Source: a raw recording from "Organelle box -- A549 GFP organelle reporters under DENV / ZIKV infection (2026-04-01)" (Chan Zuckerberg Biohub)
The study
Live A549 human lung adenocarcinoma cells, each well carrying one GFP-tagged organelle marker (SEC61B, TOMM20, EEA1 or CLTA), were imaged uninfected or after adding dengue or Zika virus, in two replicate wells each. The CLTA set has 18 dengue, 17 Zika and 17 uninfected fields; fields of one well may overlap and are not independent replicates.

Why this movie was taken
It is one field of that collection, not chosen for what it shows. Left: GFP-CLTA, a marker for clathrin-coated vesicles, as the archive's maximum projection, which may not span the whole cell depth. Right: label-free phase, one plane, reconstructed from brightfield. Grey levels; GFP is reduced in size, with gamma 0.7 and fixed contrast, and the brightest parts can saturate. Spinning-disk confocal, 0.352 µm per pixel. Four frames, at 0, 6, 12 and 18 h after the first; filming began a few hours after virus was added, dose not given. No channel reports which cells are infected. Bleaching, drift and focus are uncorrected, and cells can move, divide or detach unseen between frames.

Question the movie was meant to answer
Do GFP-CLTA distribution and brightness, cell shape and cell number change over 18 h in a dengue-virus well, and how does this compare with uninfected and Zika wells?

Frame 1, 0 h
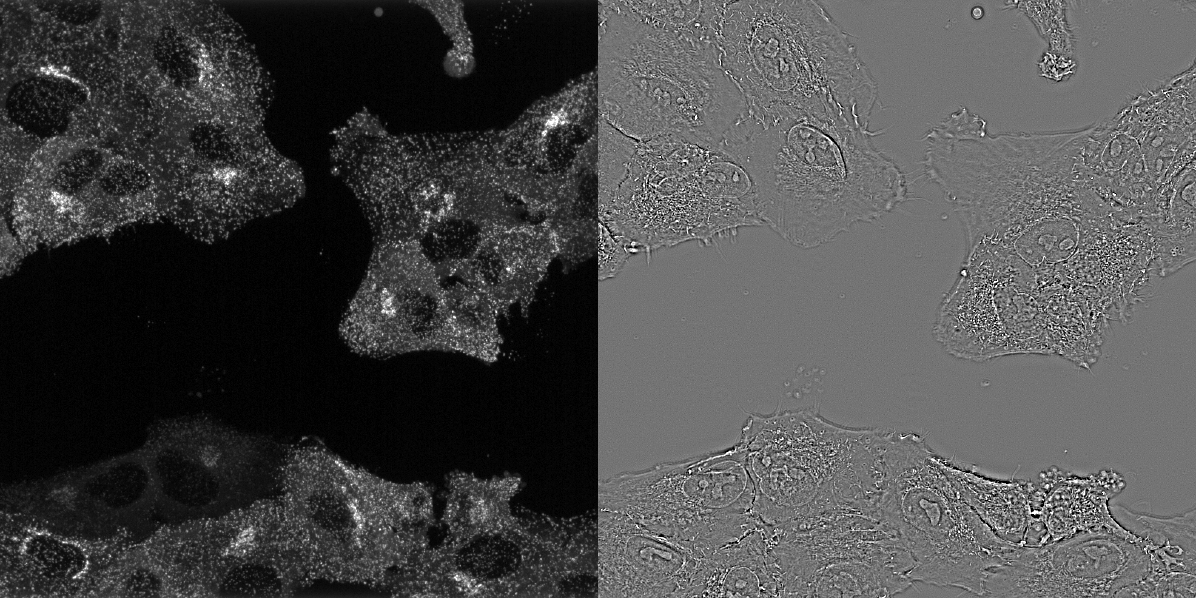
These A549 epithelial cells are running ordinary clathrin traffic, the route dengue virus uses to enter many cell types, though in A549 blocking this route raised rather than lowered yields of one serotype 3 strain (PMC4607419). Clathrin triskelions, each of heavy and light chains, assemble from a cytosolic pool into coats that bud vesicles from the plasma membrane, trans-Golgi network (TGN) and endosomes. GFP-CLTA reports those coats: fine puncta scattered to the cell margins, and even across the nuclear shadows in projection, are probably mostly plasma-membrane pits and vesicles, while the bright cluster or arc beside many nuclei fits TGN and recycling endosomes. The haze between puncta is probably unassembled clathrin, and nuclei largely exclude the marker.

The experiment asks whether infection, which builds replication sites on ER and sends new virions out through the Golgi, disturbs this layout. Filming began hours after virus was added, so the first entry wave may already be past.

For now the cells look mostly healthy: they form spread, adherent islands with thin lamellae, intact nuclei and nucleoli, and open substrate between them. A dim pair of cells in the lower island probably reflects low GFP-CLTA expression. One narrow cell ending in a rounded, granular tip is probably retracting; uninfected cells in this experiment form the same tips. At the lower island's edge a blebbing cell faces an equally coarse neighbour across a narrow cleft, so the two may be stressed or newly divided sisters. Neither sight shows infection.

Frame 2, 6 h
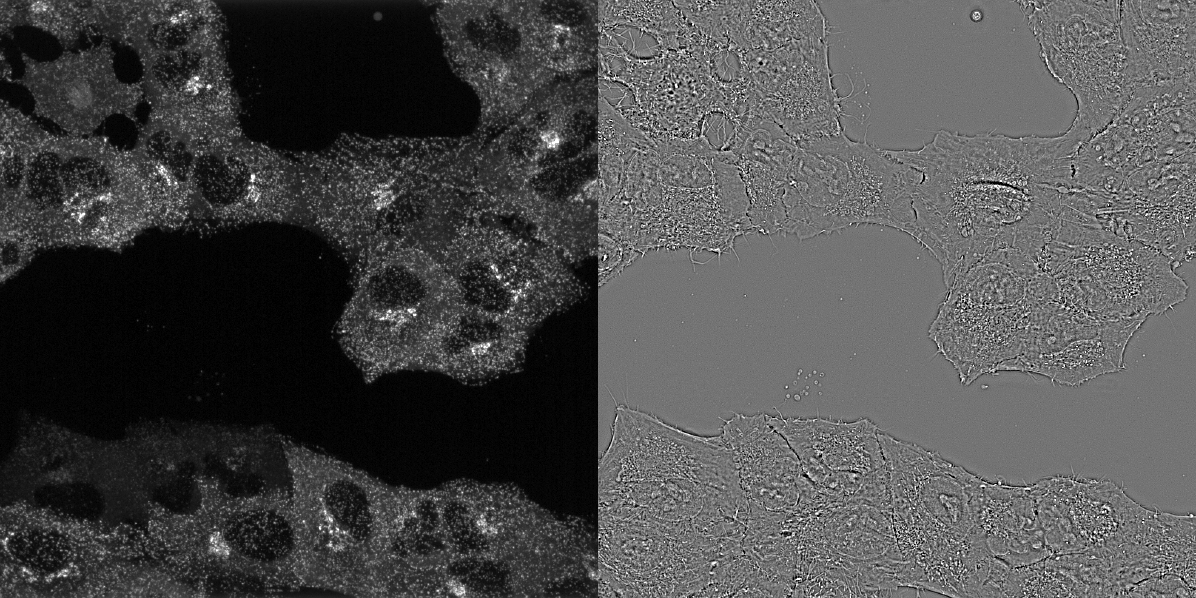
One A549 cell has entered mitosis and moved part of its clathrin onto the spindle, while its neighbours close the gaps between islands by spreading and crawling. In the upper left island that cell has no nuclear shadow and no bright juxtanuclear cluster; GFP-CLTA instead forms a diffuse, roughly 10 µm patch at its centre, about twice the surrounding haze, as expected of a spindle seen end-on or obliquely. In other work clathrin, including its A light chain, sits on the mitotic spindle and helps stabilise kinetochore fibres (PMC2994903). Smooth ovals around the cell are openings onto bare substrate, crossed by thin fibres: the margin has pulled in and left retraction fibres, as cells do when they dismantle adhesions at mitotic entry (PMC9106588).

The two upper islands, separate at 0 h, now share a continuous bridge of thin cells, with fine puncta running through it and phase-dark seams where cells meet. Actin-driven lamellae probably powered this advance, which epithelial cells make without infection. Bright juxtanuclear clusters persist beside many interphase nuclei, so TGN and endosomal clathrin has not visibly dispersed.

The blebbing pair is gone and spread cells with clear nuclei occupy its place, so those cells probably respread rather than died. The narrow, round-tipped cell is no longer recognisable. The dim patch still ends sharply at brighter neighbours, supporting cell-to-cell differences in expression.

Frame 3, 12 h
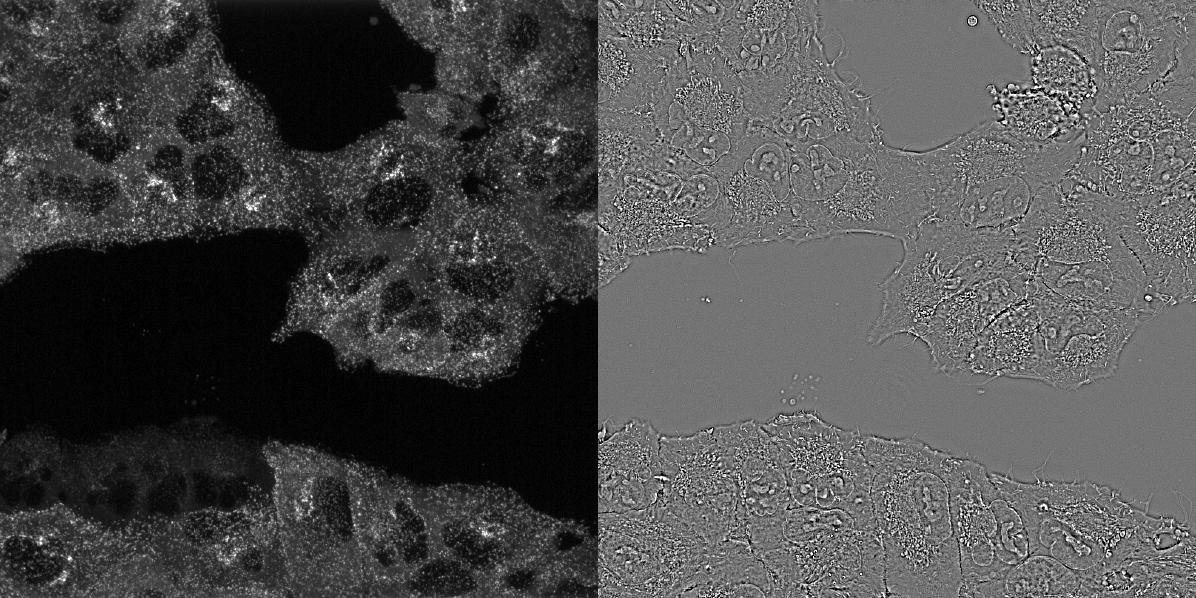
The A549 sheet keeps knitting together while two neighbouring cells at its free edge bleb, most simply as daughters finishing division. Beside the upper gap they lie side by side, similar in size, with coarse, knobbly phase texture, bleb-covered margins and a small nuclear shadow visible in the lower one; dark openings nearby show where their contacts have pulled in. In other work, blebs at the poles of dividing cells relieve the pressure raised by the contracting cytokinetic ring (PMC6933522). An uninfected well of this experiment shows the same kind of rough pair. The division itself fell between frames, so paired stress or early apoptosis is not excluded, and neither would identify dengue. The pair keeps its GFP-CLTA haze, with puncta standing out less than in spread neighbours; cells still partly rounded would overlay more cytosol on each coat in projection.

Their neighbours remain spread, with clear nucleoli and abundant puncta. The bridge has broadened, and the lower lobe has extended a pointed protrusion, consistent with continued crawling. Juxtanuclear clathrin persists, though several clusters look looser and stand out less from the haze than at 6 h, which reorientation, crowding or focus could explain. The smooth ovals at upper left are gone, as expected once a mitotic cell respreads. The dim patch still borders bright cells sharply and now holds at least four nuclei.

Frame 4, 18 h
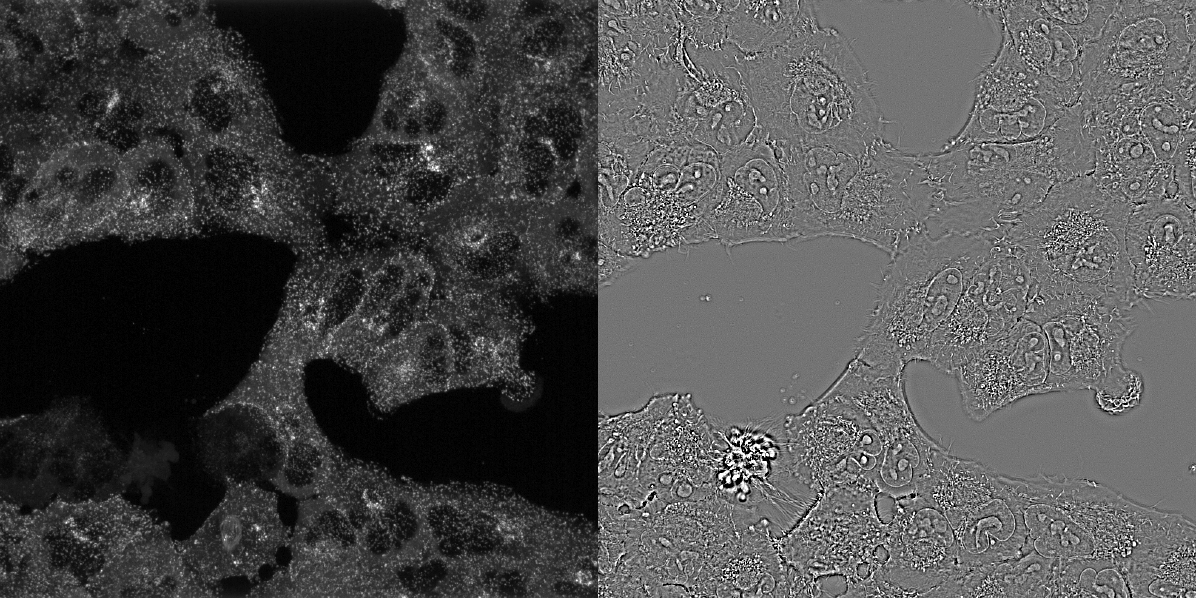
The A549 cells have now bridged the large gap, and beside the new contact one cell is dividing and another has collapsed. The upper lobe's protrusion and the lower margin meet in a broad, puncta-filled neck with smooth concave edges, as expected of an adherent sheet under actomyosin tension.

In the lower island the dividing cell carries GFP-CLTA on a clear spindle, a fibrous body about 14 µm long and 7 µm wide with tapering ends. It has no nuclear shadow, and openings line its retracted margin as they did the mitotic cell at 6 h. Clathrin is therefore still being recruited to spindles late in the movie.

Next to it the dim patch has split around a new opening, where a contracted cell is a cluster of blebs held by thin retraction fibres. Its GFP-CLTA is faint haze without clear puncta or spindle, so it probably came from the low expressers. Apoptosis is likely, though its cause, including dengue, is unknown. A separate cell at the upper lobe's outer corner ends in a rounded, ruffled tip, probably a local retraction.

Smooth, spread cells with clear nuclei now occupy the place of the blebbing pair at the upper gap, which favours respreading after division over death, though replacement by neighbours is possible.

Clathrin puncta remain abundant. Juxtanuclear clusters persist in many cells but look fainter; the cells' average GFP-CLTA is also about 13% lower than at 12 h, so bleaching or focus may account for much of this fading.

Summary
A549 cells assemble clathrin from a cytosolic pool into coats that bud vesicles from the plasma membrane, TGN and endosomes, and in mitosis they place clathrin on the spindle; actin-driven spreading and cell contacts shape the sheet. At 0 h, GFP-CLTA showed abundant fine puncta plus bright juxtanuclear clusters in separate islands. By 6 h the two upper islands had joined, and one cell had pulled in its margin and gathered GFP-CLTA into a central patch, probably a spindle seen end-on or obliquely. By 12 h the bridge had thickened and two matched cells at the upper gap were blebbing, probably as daughters finishing division; several juxtanuclear clusters looked looser. By 18 h a puncta-filled neck joined the upper lobe to the lower island, a second cell carried a clear GFP-CLTA spindle, smooth spread cells occupied the blebbing pair's place, and one cell in the dim patch had collapsed into blebs, probably by apoptosis. Cells covered about 57% of the field at 0 h and 72% at 18 h. Puncta persisted throughout, so the cells never visibly lost clathrin assembly, although whether coats were forming and budding at normal rates cannot be read from 6 h intervals.

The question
Partly. Here, puncta distribution is broadly preserved. Mean GFP-CLTA per cell area rises about 8% by 12 h and ends about 6% below its start. Juxtanuclear clusters lose contrast: the brightest 1% of the smoothed cell signal, relative to the median, falls about 27% over 18 h, mostly by 12 h. Cell shape changes through spreading, bridging, division and one probable death. The field fills by spreading, division, immigration or a mix, so net proliferation is unmeasured.

Five other fields give a limited comparison. The same contrast falls 15% and 23% in two uninfected fields, 25% and 30% in two Zika fields and 28% in another field of this dengue well. Loosening is therefore not specific to infection, and the extra fall disappears when the brightest 3% is measured instead. Uninfected GFP-CLTA brightness is steady in one field and 11% lower in the other, bracketing this one. Cover grows by 15 to 16 points in the two dengue fields against 20 to 28 in uninfected and 21 to 25 in Zika fields, but starting densities differ and both dengue fields share a well. Uninfected fields also show rounded retracting tips, blebbing pairs, mitotic rounding and curved or notched nuclei. Infected cells are unmarked, so nothing seen can be assigned to dengue.

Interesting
1. GFP-CLTA marks a 14 µm spindle at 18 h and probably another at 6 h. In other work clathrin stabilises kinetochore fibres (PMC2994903, PMC3567983), so cells in this dengue well still enter mitosis and recruit clathrin there. Confidence is high at 18 h, moderate at 6 h. Test: film at minute intervals with a DNA dye and a viral antigen stain afterwards, comparing spindle clathrin and mitotic duration in infected and uninfected cells.

2. Juxtanuclear clathrin loses contrast while peripheral puncta persist, in uninfected wells as well as here. Crowding, bleaching or focus could explain the shared part; whether infection adds to it is open. Confidence is moderate for the loss, low for any virus effect. Test: image TGN46, a recycling-endosome marker and dengue NS3 or E in the same cells, with z-stacks and bleaching controls, across all fields at matched density.

3. The low-GFP patch stays sharply bounded and holds at least four nuclei at 12 h against two at 0 h. Low expression may be inherited within a clone, by silencing or by loss of the tag. Confidence is moderate for persistence, low for clonality. Test: track lineages at minute intervals, then sort and genotype dim cells and compare total clathrin.

